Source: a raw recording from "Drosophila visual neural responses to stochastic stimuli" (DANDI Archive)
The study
The authors change ion channel expression in single cell types of the fruit fly's motion-detection circuit and ask how the timing of excitatory and inhibitory inputs relates to the speed tuning of motion detection. T4 cells, selective for the direction of light edges, receive excitation from Mi1 and Tm3 and inhibition from Mi4 and the amacrine cell CT1.

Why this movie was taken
It is one of many recordings of cell-type responses to visual stimuli, from control and manipulated flies; this clip was not chosen for its content. A living female Drosophila carries RNAi against the glutamate-gated chloride channel in Mi1 neurons. Mi1 neurons in the optic lobe express GCaMP6f (brighter when calcium rises), imaged by two-photon microscopy at 930 nm. One greyscale panel. The session used visual stimuli, but what was shown during the clip is not stored. It lasts 59.69 s (195 frames, each averaging 4 raw frames, about 0.31 s), assuming 13 Hz; the file header also gives 3 Hz, taken to be an error. Frames appear already motion-corrected, so jumps and black margins can occur; three strongly shifted raw frames were moved back. Smoothed by 1 px, fixed contrast, no bleaching correction. Horizontal stripes or uniform flicker are probably stray stimulus light. Scale not recorded; orientation may be rotated or mirrored.

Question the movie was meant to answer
Does Mi1 calcium fluorescence change over time during the visual session in this RNAi fly, and if so where and how?

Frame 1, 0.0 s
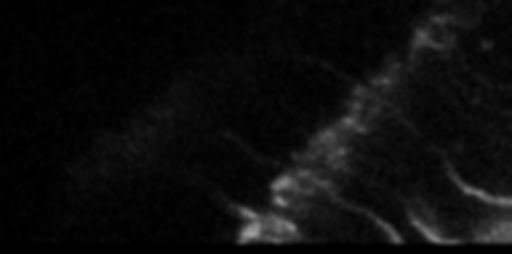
Mi1 neurons carry light-increment signals through the fly's medulla, about one cell per column, so neighbouring cells sample neighbouring points in space. In other work, the lamina neuron L1 releases glutamate that can inhibit Mi1 through the glutamate-gated chloride channel GluClα. Light hyperpolarises L1, glutamate release falls, and Mi1 is released from inhibition and depolarises, sending cholinergic excitation to T4. This synapse is not the only route: flies mutant for GluClα lose light-increment responses in Mi1, but removing the channel from Mi1 alone leaves them intact, with GABA acting through Rdl also contributing (PMC6845231). A knockdown restricted to Mi1 may therefore leave its light response largely in place.

Here the Mi1 arbors form a narrow, knotted band, a medulla layer cut across its row of columns, with thin neurites passing through it toward a much fainter parallel band that is probably another Mi1 layer, dim or out of focus. The smooth, bright processes curving away on the opposite side are probably cell-body fibres, which would make that side distal and the bright band a distal layer, though the orientation is not recorded.

GCaMP6f signal is modest and patchy, strongest in the arbors at one end of the row. One frame cannot tell whether those cells hold more calcium, express more sensor or lie better in focus, so this is only a baseline.

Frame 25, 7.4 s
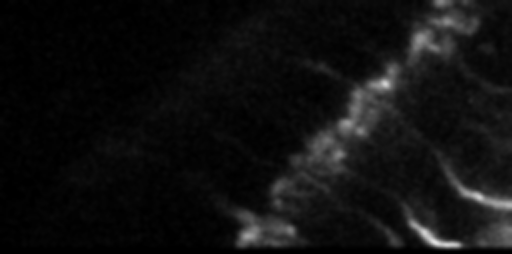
Mi1 calcium appears to rise and fall within seconds, with different cells up at different times. Much of the arbor row brightens around 2.5 s. By 3.7 s the signal is concentrated in columns nearer the initially bright end, and most of the row is dim again by 5 to 6 s. At 7.4 s the middle arbors are bright while those near that end stay low, so fixed differences in sensor expression cannot explain the whole pattern.

The cell-body fibres change too: one is bright at 3.7 s, and two are bright at 7.4 s, one of them leading toward the newly bright arbors. This suggests that calcium rises throughout individual cells, probably as depolarisation opens voltage-gated calcium channels. The faint parallel band is strongest around 2.5 to 3.7 s and then fades, as a second layer of the same cells might.

Small focus shifts could contribute, since thin neurites also come and go. Without stimulus timing, these changes cannot be assigned to light or to the knockdown.

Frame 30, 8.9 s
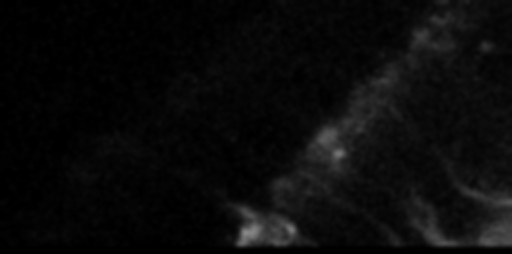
Calcium peaks across much of the Mi1 row at about 7.7 s and then collapses, so these cells have probably lost their depolarising drive together. Most of the fall takes about 0.6 s, with a slower tail to 8.9 s. Such a drop is close to what GCaMP6f's own decay allows, so the voltage change may have been faster still. Calcium entry would stop while pumps and exchangers clear the cytoplasm.

The bright cell-body fibres fade alongside the arbors, which supports the idea of cell-wide transients. The columns do not all follow equally: the compact cluster toward the far end loses about 70 per cent of its signal, but one small cluster in mid-row loses only about 40 per cent and stands out afterwards, and the arbors at the row's end nearest the fibres stay about as bright as before. Those cells may see a different part of the scene or have slower dynamics.

A slight focus change probably contributes, as the lower fibre broadens and splits into strands. Renewed inhibition from L1 through residual GluClα, other inhibition, or simple loss of excitation could each end the response. No stray stimulus light marks the rise or the fall, so nothing in this interval ties either to a visual event.

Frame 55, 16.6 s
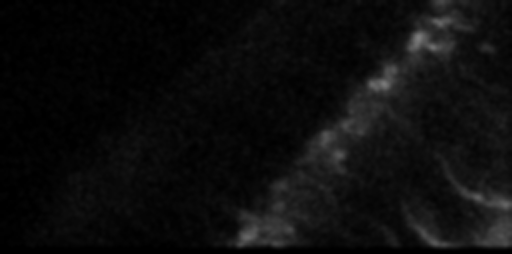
Most of the Mi1 row sinks to a calcium low and then recovers in separate short bouts, so depolarising drive has probably returned to different cells at different moments. The arbors and both cell-body fibres are dimmest near 11.4 s. Far-end arbors brighten first, at about 13.2 s, and fade by 14.5 s. A few columns midway toward the far end then brighten together with both fibres at 15.4 s. That repeated pairing strengthens the case for calcium rising throughout whole cells. By 16.6 s the fibres are already fading, while the far-end arbors are climbing again, so the columns are not in step.

The arbors nearest the fibres stay bright through the low and then lose about a third of their signal between 13.2 and 14.8 s, when other columns are dimming too. They do not recover with the others at 15.4 s and their outline blurs, which suggests that they are drifting out of focus rather than responding in the opposite sense. The mid-row cluster that outlasted the 8.9 s collapse fades by 14.2 s and partly returns at 15.4 s, so its activity was prolonged rather than permanent. The faint parallel band also rises slightly at 15.4 and 16.6 s, as a second layer of the same cells might.

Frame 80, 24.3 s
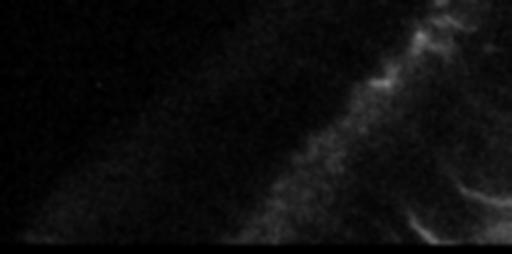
Far-end Mi1 arbors reach a brief calcium peak at 16.9 s, and then calcium falls across most of the row and stays low for several seconds, so depolarising drive to these cells has probably weakened again. By 17.8 s the bright arbor knots have sunk into diffuse signal and both cell-body fibres are dimmer. The knots also lose their outlines and extra fibre strands appear, so a focus shift probably adds to this drop.

Recovery is local. Far-end arbors partly brighten by 22.2 s and dim again, and a compact cluster next to them rises sharply between 23.1 and 23.7 s, reaching about its 16.6 s level and holding it to 24.3 s. Arbors nearest the fibres instead become dimmer and more diffuse. Similar sites brightening again could reflect repeated input, higher sensor expression or a return to focus.

The two fibres now separate in time, so they probably belong to different cells. One brightens for about half a second at 19.4 to 19.7 s, together with the mid-row columns it leads to, while the other stays faint. The second rises at 21.2 s with the columns at its own end, nearer the compact cluster. Each fibre following its own columns is what calcium rising throughout individual cells would produce.

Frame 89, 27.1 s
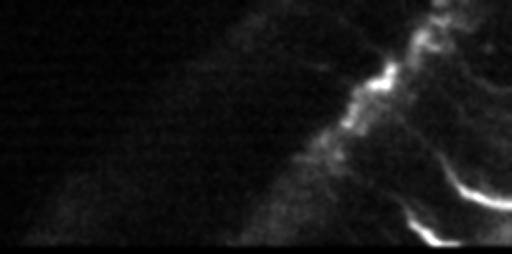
Many Mi1 cells switch abruptly from low to high calcium as stray light, probably from the visual stimulus, comes on, so a shared light response is the likeliest cause. Signal first sinks from 24.6 s, leaving the row dim and diffuse through 26.8 s. One frame later, within about 0.3 s, far-end and mid-row arbors and both cell-body fibres brighten strongly together, the compact cluster about threefold. In the same frame the dark background outside the labelled tissue roughly doubles and faint horizontal stripes appear, neither of which was present before.

The stray light itself is far too weak to account for the brightening of the cells. A change in laser power or gain would have raised every site, yet the arbors nearest the fibres and the lower part of the row do not change. The compact cluster had much the same outline at 24.3 s but was far dimmer, so refocusing alone is also unlikely, though the returning sharpness suggests it contributes.

Thin neurites now run from the fibres toward the active columns, again pairing each fibre with its own part of the row. The faint parallel band also rises slightly more than the background, as a second layer of the same cells might. If the light is the stimulus, Mi1 still responds to it despite the RNAi, as Mi1-specific loss of this channel would predict from other work (PMC6845231).

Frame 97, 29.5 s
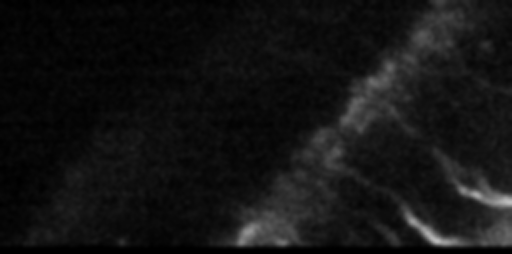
Calcium falls in the columns that rose together at 27.1 s although the stray light stays on at a steady level, so most Mi1 cells have probably given a transient response to light onset. The compact cluster is high at 27.4 s, dips at 27.7 s, partly recovers, then drops by 28.3 to 28.6 s to about half its peak and stays near there. Adaptation earlier in the visual pathway, returning inhibition or loss of excitation could each end the response while light persists. Most of these columns remain brighter than before the light came on.

Arbors nearest the fibres do the reverse, brightening at 28.6 s to be the strongest in the row by 29.5 s. A delayed response, input reaching neighbouring receptive fields later, or these arbors coming back into the focal plane could all explain it.

Focus matters here: the upper fibre dims and splits at 28.3 s, sharpens with its mid-row arbors at 29.2 s, then blurs again at 29.5 s. I therefore trust its rapid brightness changes less as a calcium measure. At 29.2 s, however, with focus close to that at 27.4 s, the compact cluster is still much dimmer, so its calcium probably did fall.

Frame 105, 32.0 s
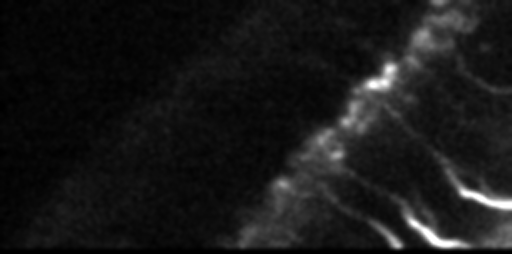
Many Mi1 cells return abruptly to high calcium just as the stray light changes character, so a change in the visual stimulus has probably driven them again. Since 27.1 s the light had been steady and striped; at 32.0 s, about five seconds on, the stripes fade while overall brightness stays similar. A partial rise in the compact cluster and upper fibre at 29.8 to 30.5 s fails, and the row is dim at 30.8 to 31.1 s. Signal recovers a little by 31.7 s, then jumps within 0.3 s in the compact cluster, the mid-row knots and the cell-body fibres. A third fibre, previously faint, now brightens along its path to a newly bright knot lower in the row, as calcium rising throughout one cell would look.

The upper fibre also sharpens from split strands to one line, so refocusing adds to the jump. At 30.5 s, however, it was similarly unsplit while the cluster was much dimmer, which favours a real calcium rise.

Arbors nearest the fibres fade by 31.1 s, before the jump, and gain only slightly at 32.0 s, so they take little part rather than reversing. Spatially distinct drive or a position partly out of focus would both fit. The parallel band rises a little more than the background, as a second layer might.

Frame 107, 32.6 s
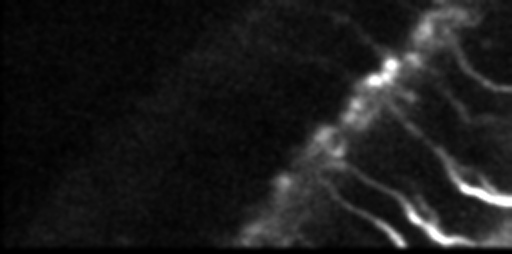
The Mi1 cells that switched on at 32.0 s raise their calcium further, so the depolarising drive has probably not yet ended. Within 0.6 s the compact cluster gains about a fifth more signal and the mid-row knots about a tenth, with no sign of the rapid collapse seen after 7.7 s. The stray light also brightens by 32.6 s, which would suit a stronger light response, but it adds far too little to explain the gain directly.

The thin neurites change too. By 32.3 s a process emerges from the compact cluster toward the faint parallel band, the cell-body fibres can be followed further to the row, and the far-end fibre brightens. Another faint fibre appears below it, and side strands beside the main fibres become clearer. Calcium reaching these processes after the arbors could contribute, but so many appearing together points to a focus shift as well.

The process beyond the cluster is probably an Mi1 axon heading to a deeper medulla layer, which supports the two-layer reading. The parallel band itself does not brighten beyond the background. The arbors nearest the fibres gain modestly but remain among the dimmer parts of the row.

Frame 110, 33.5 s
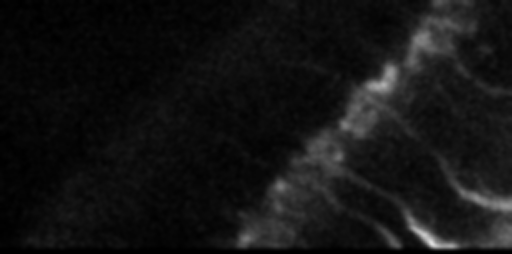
Mi1 calcium stays high until 32.9 s and then falls across most of the row as the stray light dims, so the cells have probably lost light-driven excitation. The light drops sharply at 33.2 s. In that same 0.3 s frame the compact cluster, the mid-row knots and the upper cell-body fibre lose much of their brightness, and they dim further by 33.5 s, when the light has already begun to recover. The lag is what calcium still being cleared would produce. The speed resembles the collapse after 7.7 s and is again near GCaMP6f's own decay. The cluster remains the brightest part of the row.

Fibres and arbors fall together, and the far-end fibre and thin axons toward the parallel band fade too, consistent with calcium dropping throughout the cells. The loss in the cells is many times larger than the loss of stray light, so it is not simply less light reaching the detector. Focus also shifts: knots blur, side strands vanish, and the middle fibre sharpens slightly at 33.5 s. The upper fibre, however, dims while keeping its course, which favours a real fall. Arbors nearest the fibres lose only a little, so the fall is not uniform along the row.

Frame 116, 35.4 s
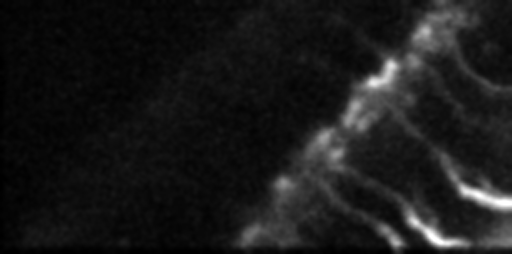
Calcium climbs again across most of the Mi1 row while the stray light is back up, so the loss of drive by 33.5 s was probably only an interruption. This rise is more gradual than the jump at 32.0 s: the compact cluster and the upper cell-body fibre brighten in steps over about a second, then stay high with fluctuations to 35.4 s. Repeated or weaker excitation, or partial relief from inhibition, could produce such a ramp.

Focus still wavers, since side strands and the far-end fibre come and go. At 34.8 s, however, the fibres have nearly the outlines they had at 33.5 s, yet the cluster and upper fibre are clearly brighter, which favours a real calcium rise. The strands that then appear beside the fibres at 35.1 s are probably neighbouring processes entering focus.

The response is widely shared but graded. The compact cluster gains about half again by 35.4 s, nearby mid-row knots about a third, and the small lower knot and third fibre rise too, the fibre about twofold. Only the arbors at the row's lowest end gain little. The parallel band brightens no more than the background, although thin axons toward it reappear.

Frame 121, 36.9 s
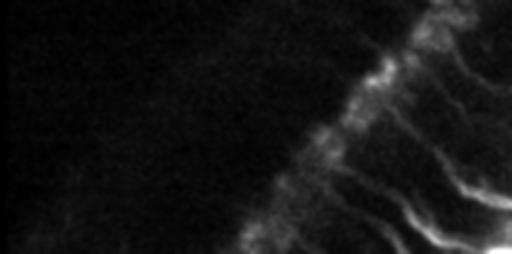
Mi1 calcium dips, rebounds and dips again in step with the stray light, so the cells are probably following brief changes in stimulus brightness. The light dims at 36.0 s, returns by 36.6 s and dims again at 36.9 s. The compact cluster falls at 36.0 s, partly recovers at 36.6 s and falls at 36.9 s, and the cell-body fibres make the same excursions more strongly. The size of these excursions far exceeds that of the stray light, so they arise in the labelled cells.

Beneath them the drive weakens. At 36.6 s the light and the fibre outlines are much as they were at 35.7 s, yet the cluster is dimmer, as is the small knot lower in the row that brightened with the third fibre at 32.0 s. Partial loss of excitation, adaptation or returning inhibition would all fit. The cluster is still the brightest part of the row at 36.9 s.

Focus adds to the fibre changes, because the fibres broaden into strands at 36.9 s. Arbors nearest the fibres hardly change, so they again take little part, and the parallel band stays dim.

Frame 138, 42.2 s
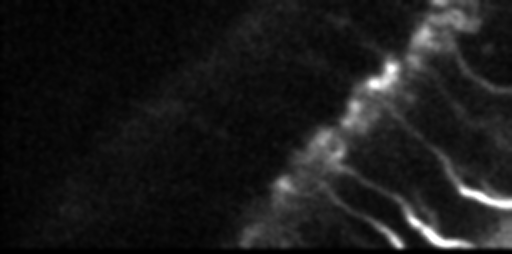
Mi1 cells lose calcium when steady, striped stray light returns and regain it when that phase ends, so a repeating visual stimulus is probably setting their activity. The stripes are back from 37.2 to 41.5 s, and the row is dim at 37.2 to 37.8 s. Calcium does not stay flat: the compact cluster partly recovers at 38.5 to 39.1 s and 40.0 s, is low at 40.3 s, and recovers by 41.2 s. Once the stripes fade at 41.8 s the whole row climbs, and at 42.2 s, as the light brightens, mid-row knots, far-end arbors and the cell-body fibres are all near their earlier maximum. The row was likewise low under striped light before 32.0 s and high after it faded, so high calcium again goes with the unstriped phase, about ten seconds later.

At 41.2 s the upper fibre still shows the side strand it had at 40.3 s, yet the cluster is far brighter, which favours real calcium changes; sharper outlines at 39.1 and 42.2 s suggest focus adds to them.

The third fibre and the small lower knot peak together at 38.2 s, dim together at 39.7 s and brighten together afterwards, supporting their belonging to one cell. Arbors nearest the fibres join only weakly. The parallel band brightens faintly at 42.2 s, as a second Mi1 layer might.

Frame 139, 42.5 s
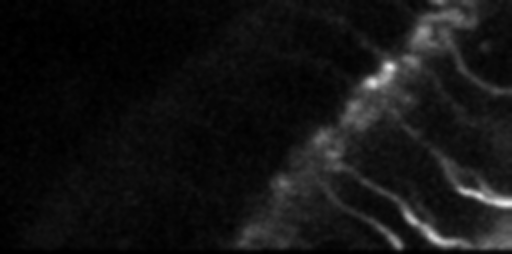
Calcium appears to fall in much of the Mi1 row as the stray light drops sharply, so these cells have probably lost part of their light-driven excitation. Mid-row knots and the small lower knot lose a third or more of their brightness within 0.3 s, while the compact cluster loses about a quarter and remains the strongest site. Its cells may still be excited, or may simply have more calcium left to clear. The third fibre fades with the lower knot, further support for their belonging to one cell.

The background outside the labelled tissue dims in the same frame, as it did at 33.2 s when the row also fell. The loss in the cells is much larger than the loss of stray light, so the response is more than an optical offset. Focus has also shifted: mid-row knots blur, the upper fibre shows its side strand again, and the thin axon leaving the compact cluster becomes clearer while most arbors dim. How much of this one-frame drop is calcium therefore remains uncertain.

The parallel band fades too, and part of that fading is the loss of stray light.

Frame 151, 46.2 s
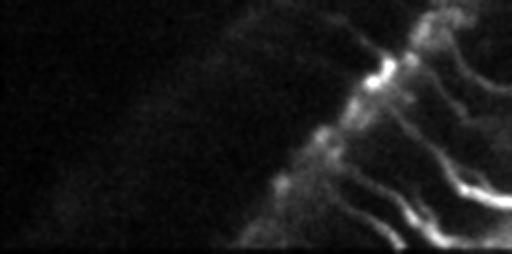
Mi1 cells across most of the row dip briefly and then regain high calcium, so depolarising drive has probably been renewed while the stray light keeps fluctuating. The row is lowest at 42.8 s, when the light is still dim. Light and calcium both return at 43.1 s, the compact cluster jumping by more than half within 0.3 s. Calcium then climbs to a row-wide peak at 44.6 s, when the mid-row knots are at least as bright as at 42.2 s, sags at 44.9 to 45.2 s, and rises again by 46.2 s, when the cluster reaches its highest level so far. The cluster leads, but far-end arbors, mid-row knots, the small lower knot and the fibres share these rises; only the arbors nearest the fibres stay low.

The axon leaving the cluster toward the parallel band brightens with the last jump, as calcium rising throughout one cell would look. A faint cell-body fibre below the far-end one also becomes clear by 46.2 s as the knot at its row end brightens, so they probably belong to the same cell.

Focus contributes: the upper fibre narrows to one strand and dims at 44.9 s, then splits again. Its side strand is present at 42.5, 45.5 and 46.2 s, however, yet the cluster is brightest at 46.2 s, which favours a real rise. The parallel band is faintly brighter at 44.6 s, with no sustained response.

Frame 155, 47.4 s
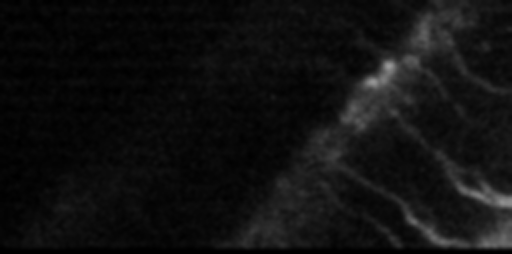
Mi1 calcium drops across most of the row within about 0.3 s of 47.1 s, just as steady, striped stray light returns, so the visual stimulus has probably withdrawn the drive to these cells. Before that, the cluster dips at 46.5 s with a brief dimming of the light and recovers at 46.8 to 47.1 s, then falls by about 40 per cent. Mid-row knots, far-end arbors and all the main cell-body fibres fall with it, and the axon leaving the cluster nearly disappears. The third fibre and small lower knot again fade, partly recover and fade together, as parts of one cell would.

Focus adds to the loss, since the knots blur at 47.4 s. The upper fibre, however, shows much the same split strands as at 46.5 s while it and the cluster are far dimmer, which favours a real calcium fall. The speed is near the limit of GCaMP6f's decay.

The high-calcium phase that ends here lasted about five seconds, like the one that ended near 37 s, and both ended when stripes returned. The stripes at 27.1 s came with a rise because the light was then switching on from darkness. Mi1 therefore probably responds to light onset and to fluctuating light more strongly than to the steady phase.

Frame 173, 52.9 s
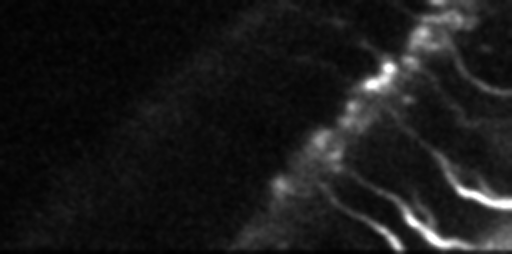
Mi1 calcium stays low for about four seconds of steady, striped stray light and then climbs across most of the row as the stripes fade, so the repeating stimulus has probably restored the drive. The compact cluster sinks to its low between 49.2 and 50.8 s, apart from a brief brightening with the far-end arbors at 50.5 s. It recovers from 51.4 s, as the stripes fade at about 51.7 s, and is bright by 52.3 s with the far-end arbors. Mid-row knots, the small lower knot and the third fibre follow mainly by 52.3 to 52.9 s, again paired as parts of one cell would be. This staggering could mean that input reached neighbouring columns at different times, or that their excitation differed in strength.

The row dips at 52.6 s, and at 52.9 s it jumps as the light brightens. Knots also sharpen then, so focus adds to the final rise. At 52.0 s, however, the middle fibre keeps the side strand it had at 51.1 s while the cluster is far brighter, which favours real calcium entry.

Arbors nearest the fibres are clearest at 48.3 s and around 51 s and are dimmer as the others rise. Opposite timing or a tilt of the focal plane would both fit. The parallel band brightens faintly at 52.9 s, with axons leading toward it, which gives some support for a second-layer response.

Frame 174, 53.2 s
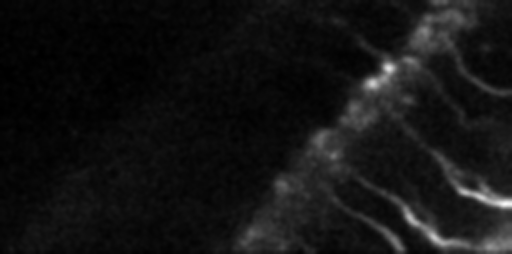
Mi1 calcium probably falls across the row as the stray light dims sharply, the third such pairing after 33.2 and 42.5 s, so these cells seem to follow short changes in stimulus brightness. Within one frame the compact cluster loses about a third of its signal while remaining the strongest site, and the mid-row knots, far-end arbors, small lower knot and third fibre all weaken. A 0.3 s drop is within reach of GCaMP6f's decay if calcium entry stopped, and the cluster's cells may still be excited or simply have more calcium left to clear.

A focus shift accompanies the change, so how much drive has been lost is uncertain: the knots blur, the axon leaving the cluster becomes clearer, and the far-end fibre dims less than its nearby arbors. Nearly the same combination appeared at 42.5 s, when the light also dropped, so movement linked to the stimulus could contribute to both.

Arbors nearest the fibres become slightly clearer, as opposite timing or refocusing would produce. The parallel band fades with the knots, partly through the loss of stray light, so its brightening at 52.9 s is weak evidence for a second-layer response.

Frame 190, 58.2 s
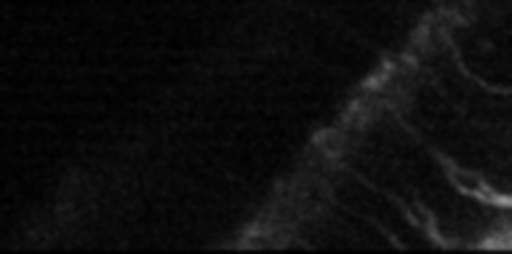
Mi1 cells sustain high calcium while the stray light fluctuates and lose it along most of the row when steady, striped light returns, so the stimulus has probably again set the length of the response. The fall at 53.2 s was a brief dip: the compact cluster is brighter again by 53.5 s, reaches highs around 54.8 to 56.0 s, dips at 56.3 s with another dimming of the light, and is as high as before at 56.9 s. The small lower knot and third fibre brighten together at 54.8 s and then weaken, again as parts of one cell would.

The collapse is steepest between 56.9 and 57.2 s, when the stripes reappear, and continues to 58.2 s, taking cluster, mid-row knots, far-end arbors and cell-body fibres down together. Focus shifts too, but the split strands at 56.6 and 58.2 s look similar while the cells are far dimmer, favouring real calcium clearance. Arbors nearest the fibres are already dim and change little.

This is the third high-calcium phase of about five seconds to end as stripes return, after those ending near 37 and 47 s. Such regular timing is hard to explain by chance focus shifts and points to a stimulus that alternates about every five seconds.

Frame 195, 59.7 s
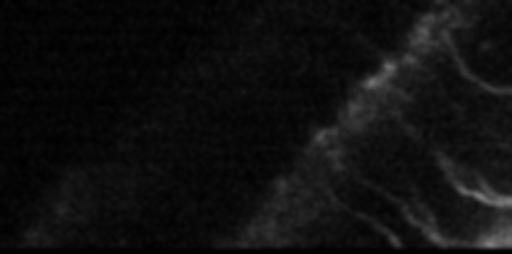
Most Mi1 cells stay at low calcium while the steady, striped stray light continues, so strong depolarising drive has probably not returned by the movie's end. The compact cluster changes little overall, and the mid-row knots never regain their height of 56 s. The simultaneous blur of knots and fibres at 58.8 s, reversed by 59.1 s, is mainly a focus shift.

A small local rise may be real. At 59.1 s the third fibre and small lower knot brighten well above their 58.5 s level, although neighbouring fibres keep similar outlines, and both fade by 59.7 s, again as parts of one cell would. Far-end arbors and their fibre gain modestly by 59.4 s, while arbors nearest the fibres become slightly dimmer and more diffuse.

Over the whole movie, Mi1 calcium does rise and fall in this RNAi fly, often in many columns together but not uniformly along the row. After the light came on at 27.1 s, the row was high in the phases of fluctuating light and low in the steady phases, so Mi1 very probably still responds to vision despite the RNAi. One clip cannot show whether the size or timing of that response differs from a control fly's.

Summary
Mi1 neurons relay light increments, about one cell per medulla column, to T4. In other work, glutamate from L1 can inhibit Mi1 through GluClα, the channel targeted here, but losing it in Mi1 alone leaves light-increment responses intact because other inhibition contributes (PMC6845231). GCaMP6f reports the calcium that probably enters when Mi1 depolarises.

For the first 27 s no stray light is visible. Mi1 calcium was mostly low, with local bouts and one row-wide transient near 7.7 s that collapsed by 8.9 s. At 27.1 s stray light, probably the stimulus, came on, and within about 0.3 s many columns and cell-body fibres brightened together, then partly faded under steady light. From then on calcium followed alternating phases of about five seconds. It was high when the light fluctuated (32.0 to 36.6, 41.8 to 47.1 and 51.7 to 56.9 s) and lower, with brief partial recoveries, when the light was steady and striped (about 28 to 31.7, 37 to 41.5, 47.4 to 51.4 and from 57.2 s). One compact cluster was usually the strongest site. Arbors at the row's end nearest the fibres followed these phases little and faded slowly, apart from a rise at 28.6 to 30.8 s. Focus shifts accompanied many changes.

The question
Yes: Mi1 fluorescence changes over time in this RNAi fly, and much of the change tracks the stray stimulus light. The compact cluster averages about 60 per cent more signal in fluctuating phases than in steady ones, and far-end and mid-row arbors and the fibres follow, whereas the lowest arbors do not. During fluctuating phases the row also dips when the light dims (33.2, 42.5, 53.2, 56.3 s), by several times more than the stray light itself could add. A change in laser power or gain at 27.1 s is unlikely, since part of the row did not brighten. Focus cannot be excluded as a contributor, but frames with similar fibre outlines and different brightness (46.5 and 47.4 s; 56.6 and 58.2 s) and the regular timing argue against focus alone. The stimulus itself is not recorded. Other flies of the dataset, controls and GluCl RNAi alike, show Mi1 signal alternating with the same period of about ten seconds, so light-driven activity clearly survives the knockdown; whether its size or speed changes cannot be judged from single clips.

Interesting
First, Mi1 gives a large response when light appears, which roughly halves within about 1.5 s although light persists, and is then driven more by fluctuating than by steady light. Adaptation or inhibition outside GluClα could do this. Confidence is moderate; align many trials to the recorded stimulus and compare RNAi and control flies.

Second, each cell-body fibre follows its own columns. The small lower knot and third fibre brighten and fade together (32.0, 38.2, 42.2, 54.8, 59.1 s) more closely than either follows the rest of the row, and the middle and upper fibres each track different mid-row columns. Calcium therefore probably rises throughout single cells, cell-body fibre included. Confidence is moderate to high, since focus could still affect both parts. A calcium-insensitive red marker would separate calcium from movement; blocking voltage-gated calcium channels would test the entry route.

Third, the row-wide transient at 7.7 s occurs with no visible stray light. It could be spontaneous activity, a stimulus too dim to leak into the image, or movement of the brain. Confidence in any one cause is low; recordings in complete darkness with a motion marker would decide.

